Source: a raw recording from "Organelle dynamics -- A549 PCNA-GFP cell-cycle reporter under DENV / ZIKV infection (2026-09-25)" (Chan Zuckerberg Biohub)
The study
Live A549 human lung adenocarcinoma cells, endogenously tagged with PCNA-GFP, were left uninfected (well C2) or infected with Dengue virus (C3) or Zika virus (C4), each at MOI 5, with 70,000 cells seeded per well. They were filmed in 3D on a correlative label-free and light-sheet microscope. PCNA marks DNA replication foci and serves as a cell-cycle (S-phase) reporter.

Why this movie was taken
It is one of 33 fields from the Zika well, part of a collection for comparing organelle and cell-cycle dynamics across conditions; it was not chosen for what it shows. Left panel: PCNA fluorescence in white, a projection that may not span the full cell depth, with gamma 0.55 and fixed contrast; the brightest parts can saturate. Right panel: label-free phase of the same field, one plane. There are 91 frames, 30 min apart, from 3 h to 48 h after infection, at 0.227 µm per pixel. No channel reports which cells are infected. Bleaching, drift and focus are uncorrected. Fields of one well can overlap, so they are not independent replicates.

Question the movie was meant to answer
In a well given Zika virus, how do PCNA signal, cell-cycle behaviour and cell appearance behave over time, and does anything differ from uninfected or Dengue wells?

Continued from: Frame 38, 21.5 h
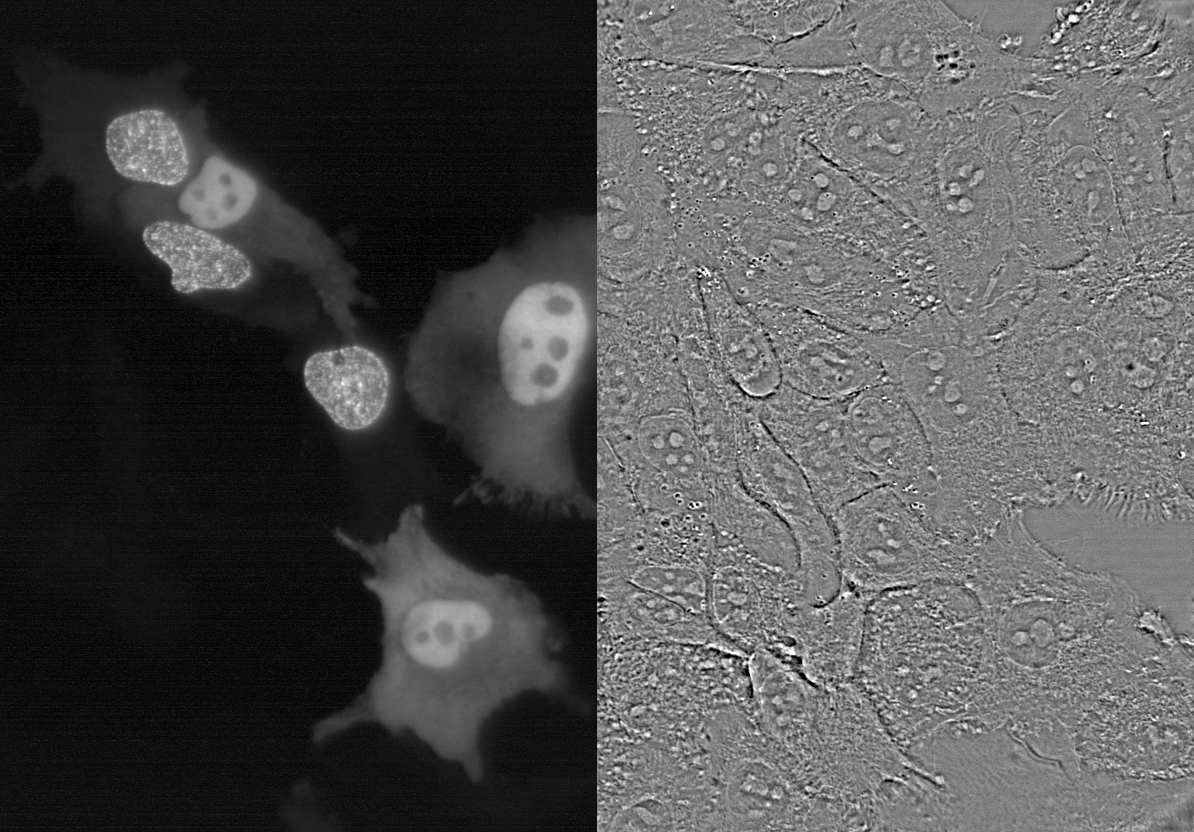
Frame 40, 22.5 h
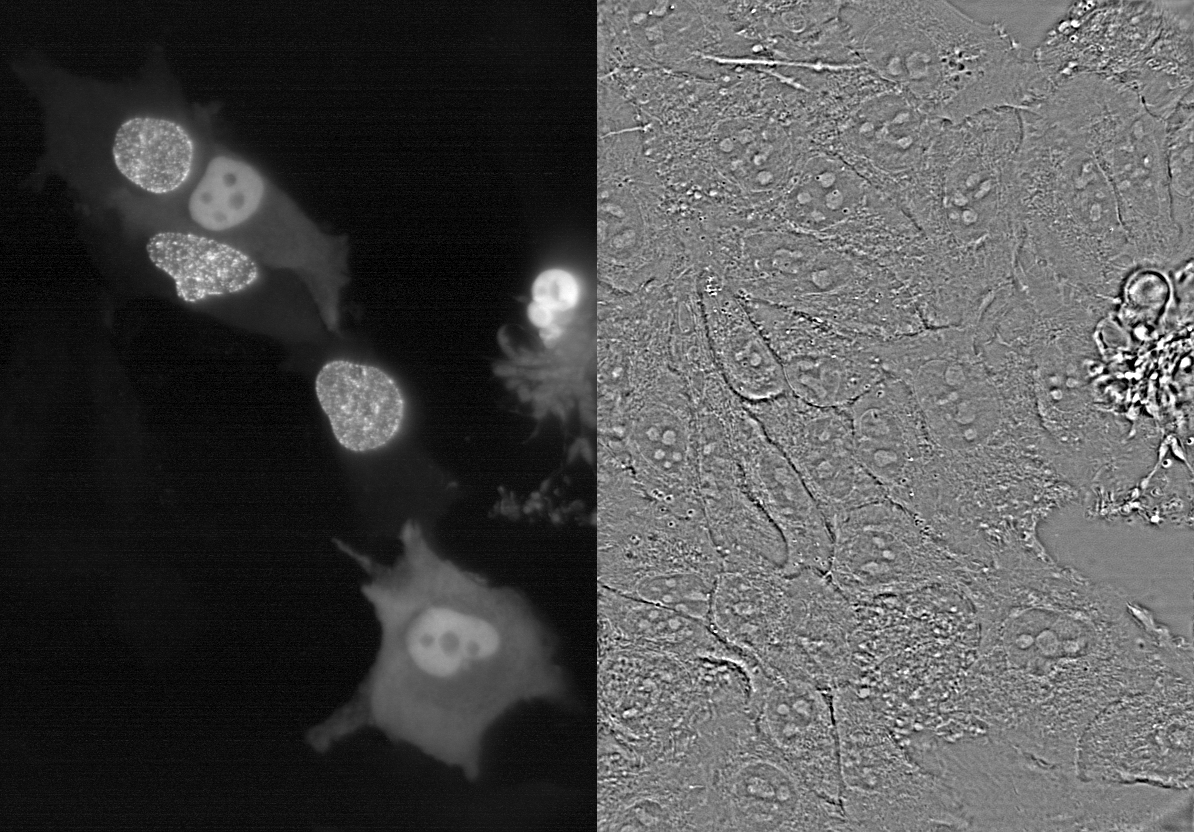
The large GFP cell has died, probably by apoptosis. Between 21.5 and 22.0 h it collapses from a broad, flat cell into a blebbed mass, its nucleus breaking up into bright, rounded bodies and its former margin left behind as adhesion remnants. Mitosis would spread PCNA through a rounded cell; here GFP stays concentrated in the compact bodies, suggesting that the fusion is trapped with condensing chromatin. The shrunken cytoplasm still holds GFP at 22.0 h, arguing against immediate lysis. By 22.5 h the remains extend finger-like processes, probably late blebbing. The cell showed no foci beforehand, so prolonged arrest may have preceded death; Zika is one possible cause, stress another.

Death is confined to this cell. The three daughters in S phase keep many foci, with rim foci distinct, while the fourth and the remaining older GFP cell stay smooth. Near the lower gap, a cell becomes coarsely granular again from 22.0 h, so this texture can recur without immediate collapse.

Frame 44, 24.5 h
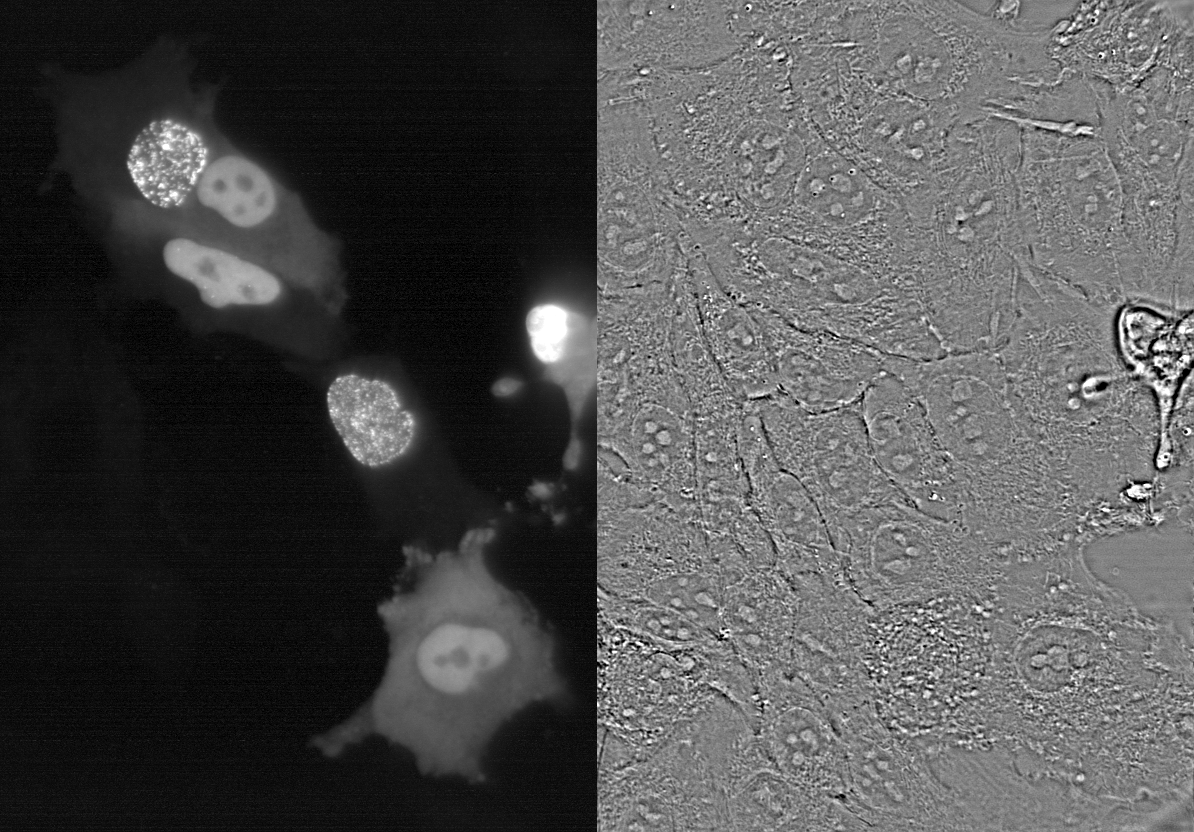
One PCNA-tagged daughter has finished replicating its DNA. In the irregular nucleus, foci become fewer and larger from 23.0 to 24.0 h, the late-S pattern, then nearly all vanish by 24.5 h as PCNA is unloaded, leaving a smooth nucleus with a few residual spots. If this is the first daughter to enter S, as its shape suggests, replication took about 11 h, so its earlier slow progress was not a block. The upper replicating daughter follows, its foci coarsening by 24.5 h, while the isolated one keeps many finer foci. The fourth daughter stays smooth about 16.5 h after birth.

The dead cell keeps contracting: its many fingers consolidate into a few thick processes, and one bulb appears separate by 24.5 h. Cytoplasmic GFP persists, suggesting that gross membrane rupture has not yet followed apoptosis.

The remaining older GFP cell ruffles without foci. The granular cell stays coarsely vesiculated yet spread, so its texture has not led to collapse.

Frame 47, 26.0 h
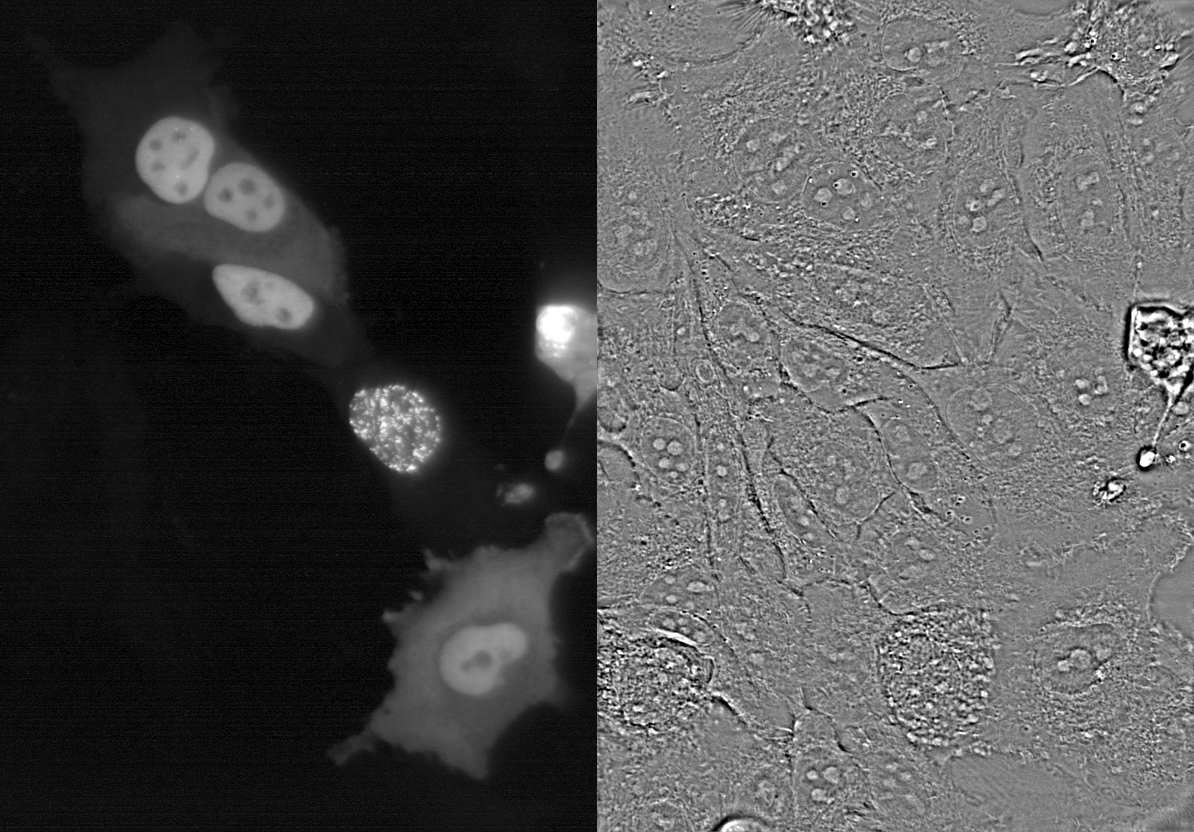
A second daughter has completed DNA replication: the upper nucleus condenses its PCNA into fewer, larger late-S foci at 25.0 h, then is almost smooth by 25.5 h as the clamp is unloaded. Its S phase lasted roughly 10 to 11 h, much like the first finisher, which has now spent about 1.5 h in apparent G2 without rounding. The isolated daughter is moving from mid to late S; its foci brighten and merge, including clusters inside the nucleus that probably mark heterochromatin around nucleoli. The fourth daughter stays smooth about 18 h after birth.

The dead cell compacts further, its process thinning to a thread with a terminal bulb, while GFP remains in the shrunken cytoplasm. The surviving older GFP cell extends a broad ruffle beside the debris, and the sheet narrows the lower gap.

The granular cell smooths slightly at 25.0 h, then contracts with a sharp, rounded border. Cells at the upper edge also draw in, leaving retraction fibres; premitotic rounding, stress or viral damage are all possible.

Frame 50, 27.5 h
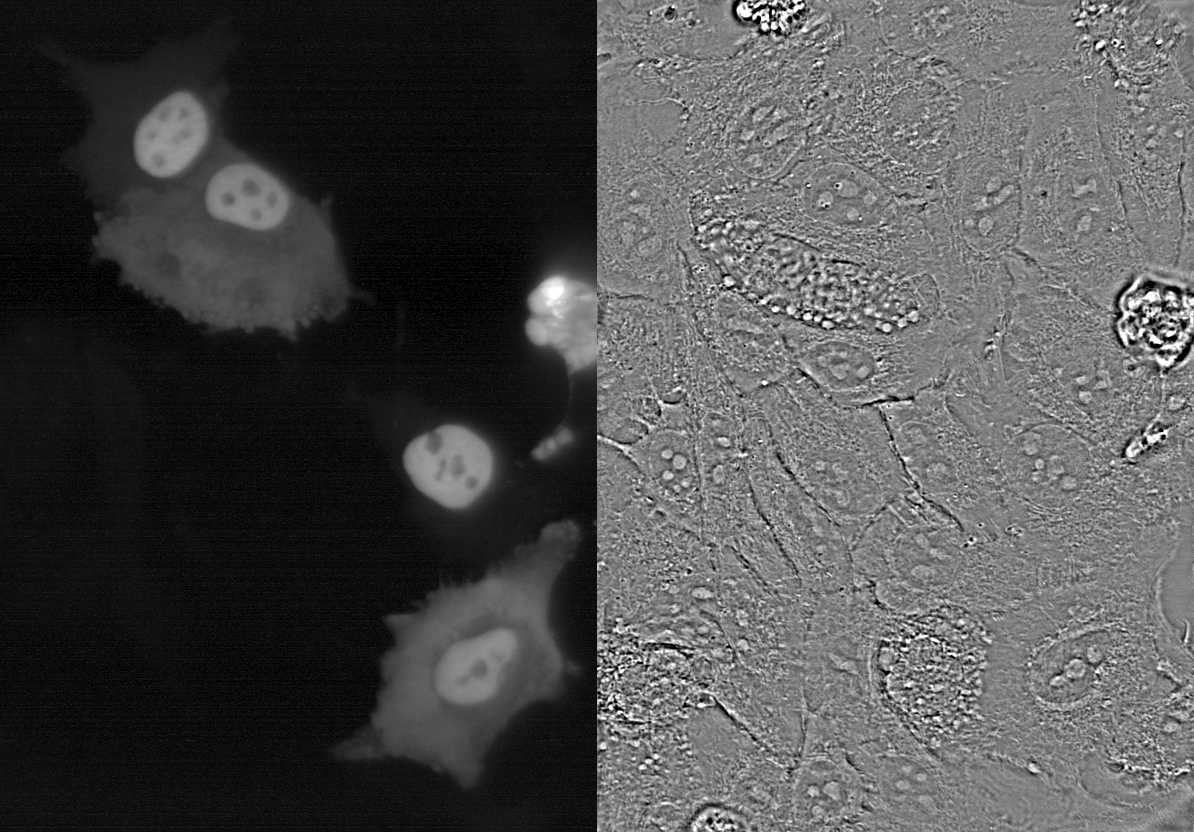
One PCNA-tagged daughter, the first to finish S phase, divides after about 2 h of G2. It rounds into a sphere with GFP throughout at 26.5 h, as expected after envelope breakdown, and by 27.0 h has cleaved into two adjoining, flattening cells, with a seam between them in both GFP and phase. By 27.5 h the pair is vesicle-rich and overlaps closely enough to look like one outline. Two GFP-poor hollows now lie beside slightly brighter, ill-defined patches, so PCNA re-import has barely begun 30 min after cleavage and lags behind the earlier divisions. The hollows exclude GFP and are more likely cytoplasmic than nuclear, though neither channel identifies them.

The isolated daughter completes replication: its foci become fewer and larger at 26.5 h, then nearly vanish by 27.0 h, ending an S phase of roughly 12 to 13 h. The second finisher remains in apparent G2 after 2 h, and the fourth daughter is still smooth.

The dead cell rounds into blebs that retain GFP. The contracted granular cell neither rounds further nor divides, weakening the premitotic reading. At the upper edge, another cell compacts into refractile, bleb-like lumps, possibly dying.

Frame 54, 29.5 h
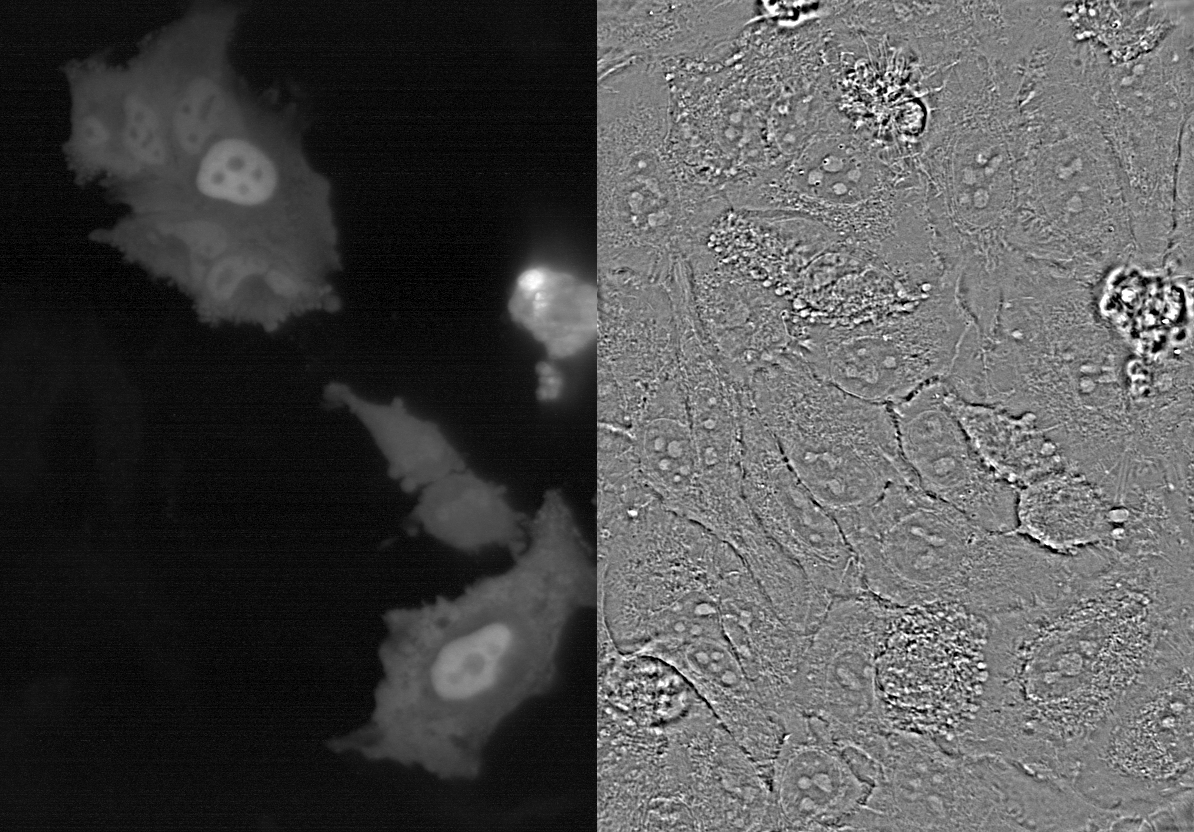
The two remaining PCNA-tagged daughters that completed S phase now divide, showing that late replication did not block mitosis. The upper cell becomes a sphere filled with GFP at 28.0 h, about 2.5 h after losing its foci, and splits by 28.5 h. By 29.5 h one of its daughters has a single nucleus, while the other has a nucleus plus a small separate body, possibly a micronucleus from missegregation. The isolated cell spreads GFP throughout by 29.0 h, then cleaves by 29.5 h, a G2 of roughly 2 h.

The first pair born in this round of mitosis regains nuclear PCNA from 28.0 h, but in misshapen nuclei: one curves around a GFP-poor hollow, the other is a ring-like body with smaller lobes. Faulty chromosome segregation or envelope reassembly could produce this, as could a crowded cytoplasm pressing on soft new nuclei; Zika cannot be assigned as the cause. The fourth daughter stays smooth, about 21.5 h after birth.

Two untagged cells are probably dying. A granular cell toward the lower left is rounded and refractile by 28.5 h, and an upper cell collapses abruptly into spiky blebs at 29.0 h and stays so. The surviving older GFP cell turns more granular but remains spread.

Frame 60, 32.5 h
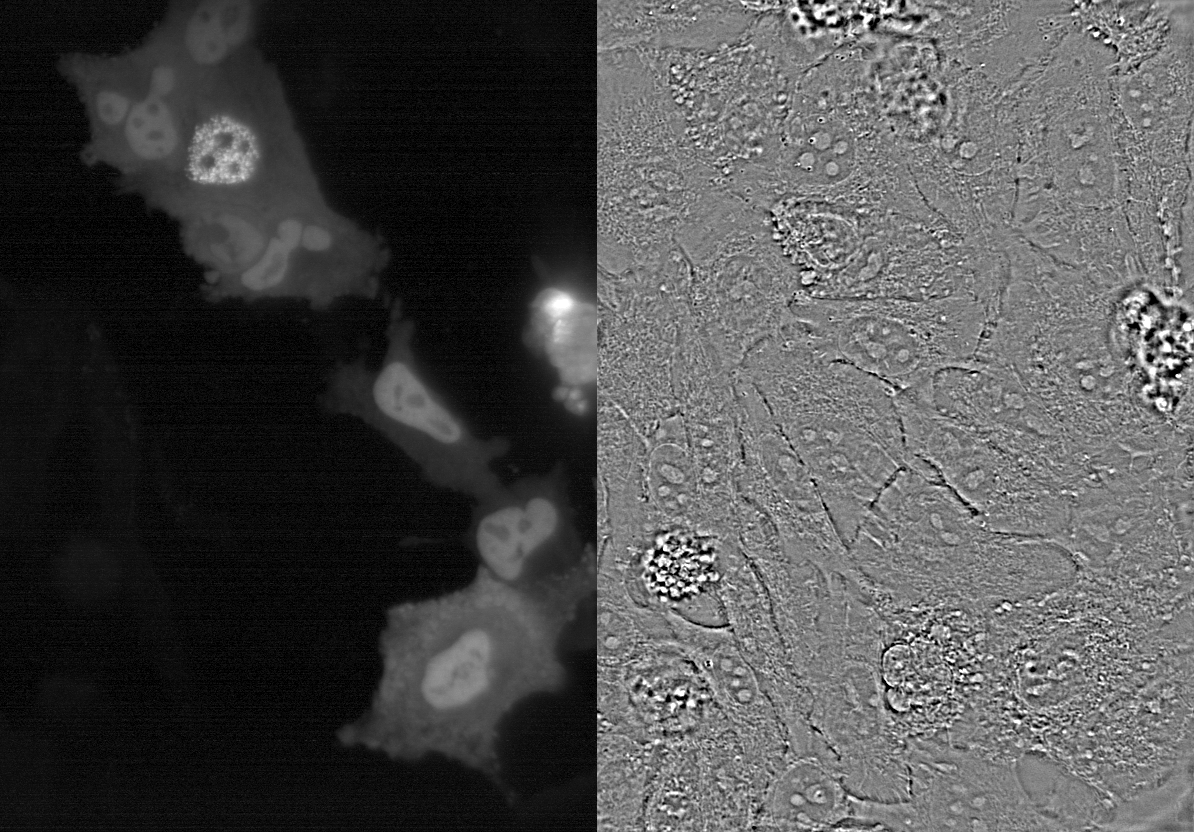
The fourth PCNA-tagged daughter finally begins replicating its DNA, so its long G1 was a delay rather than permanent arrest. Its nucleus is smooth at 31.0 h, then fills with fine foci by 31.5 h that brighten through 32.5 h as more origins load the clamp. That is about 23.5 h after birth, against roughly 8 h for its sister; Zika, stress or inherited damage could each explain the lag.

The isolated cell's two daughters rebuild import-competent nuclei quickly: PCNA concentrates in both by 30.0 h, and they respread without foci, probably in G1, though one nucleus is cleft. The earlier two divisions leave abnormal nuclei. One upper daughter has a pinched nucleus beside a small separate body, and the lower pair keeps curved, ring-like and multilobed nuclei that still bend around GFP-poor hollows. Because these shapes persist, missegregation, faulty reassembly or indentation by a cytoplasmic mass is likely.

An untagged cell on the left side of the sheet turns granular at about 30.5 h and has contracted into refractile blebs by 32.5 h, probably dying; the gap in the sheet has closed. The surviving older GFP cell shows no foci and stays spread.

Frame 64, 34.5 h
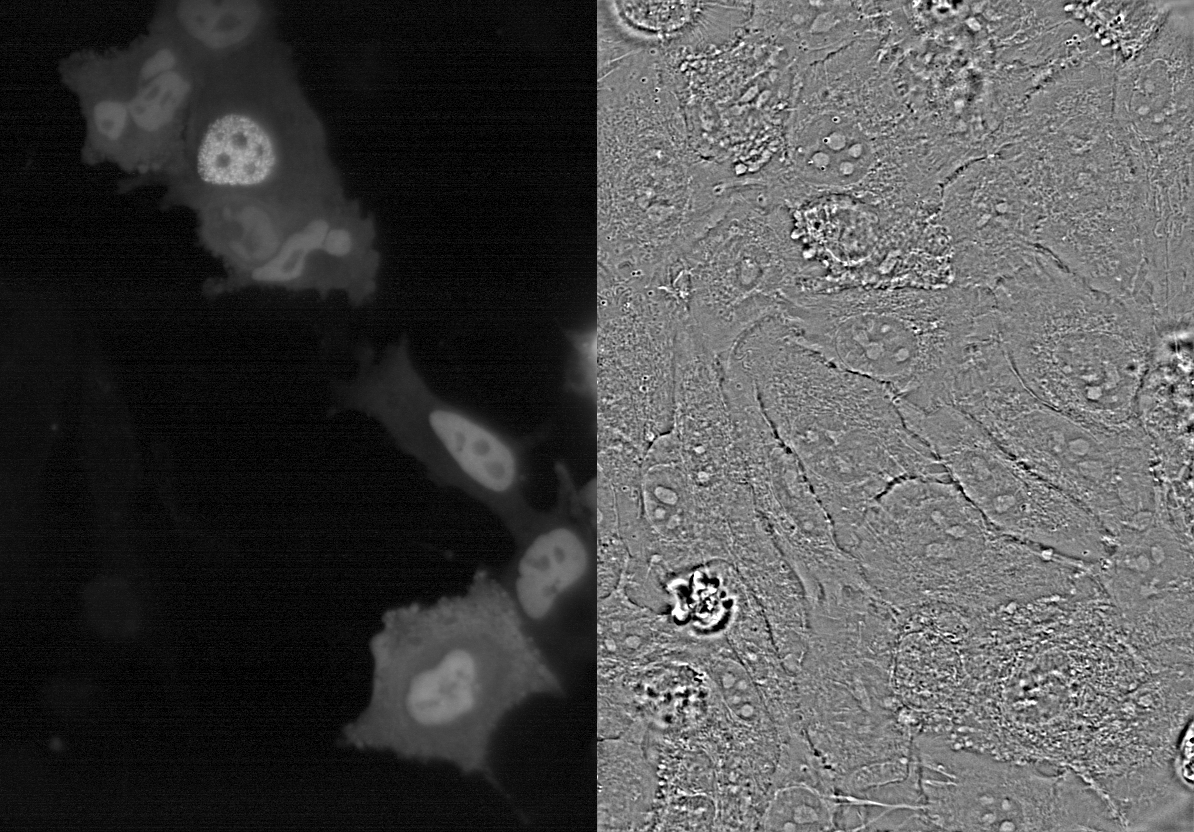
The isolated cell's two daughters are repairing their nuclear shape as they spread and crawl through G1. One nucleus changes from a pinched tadpole to a smooth, tapered ellipse by 34.5 h, while its sister's deep cleft shallows. Continued nuclear growth and changing cytoskeletal tension could both round them, so early lobing need not mean lasting damage. Neither shows foci about 5 h after birth. The two earlier divisions remain different: their separate nuclear bodies persist, and one nucleus stretches into a serpentine form, supporting a lasting defect from mitosis.

The fourth daughter keeps many fine foci 3 h into S phase, so its late start has not visibly blocked early replication.

An untagged cell near the upper edge draws in on retraction fibres at 33.0 h, appears as two adjoining bodies at 33.5 h and is flat by 34.0 h, probably having divided. The refractile cell on the left side of the sheet shrinks into a few dense lumps, supporting death. Below the replicating fourth daughter, the abnormal lower pair stays packed with coarse vesicles and shows a sharper border by 34.5 h, while remaining attached; stress after a faulty division or Zika could explain this.

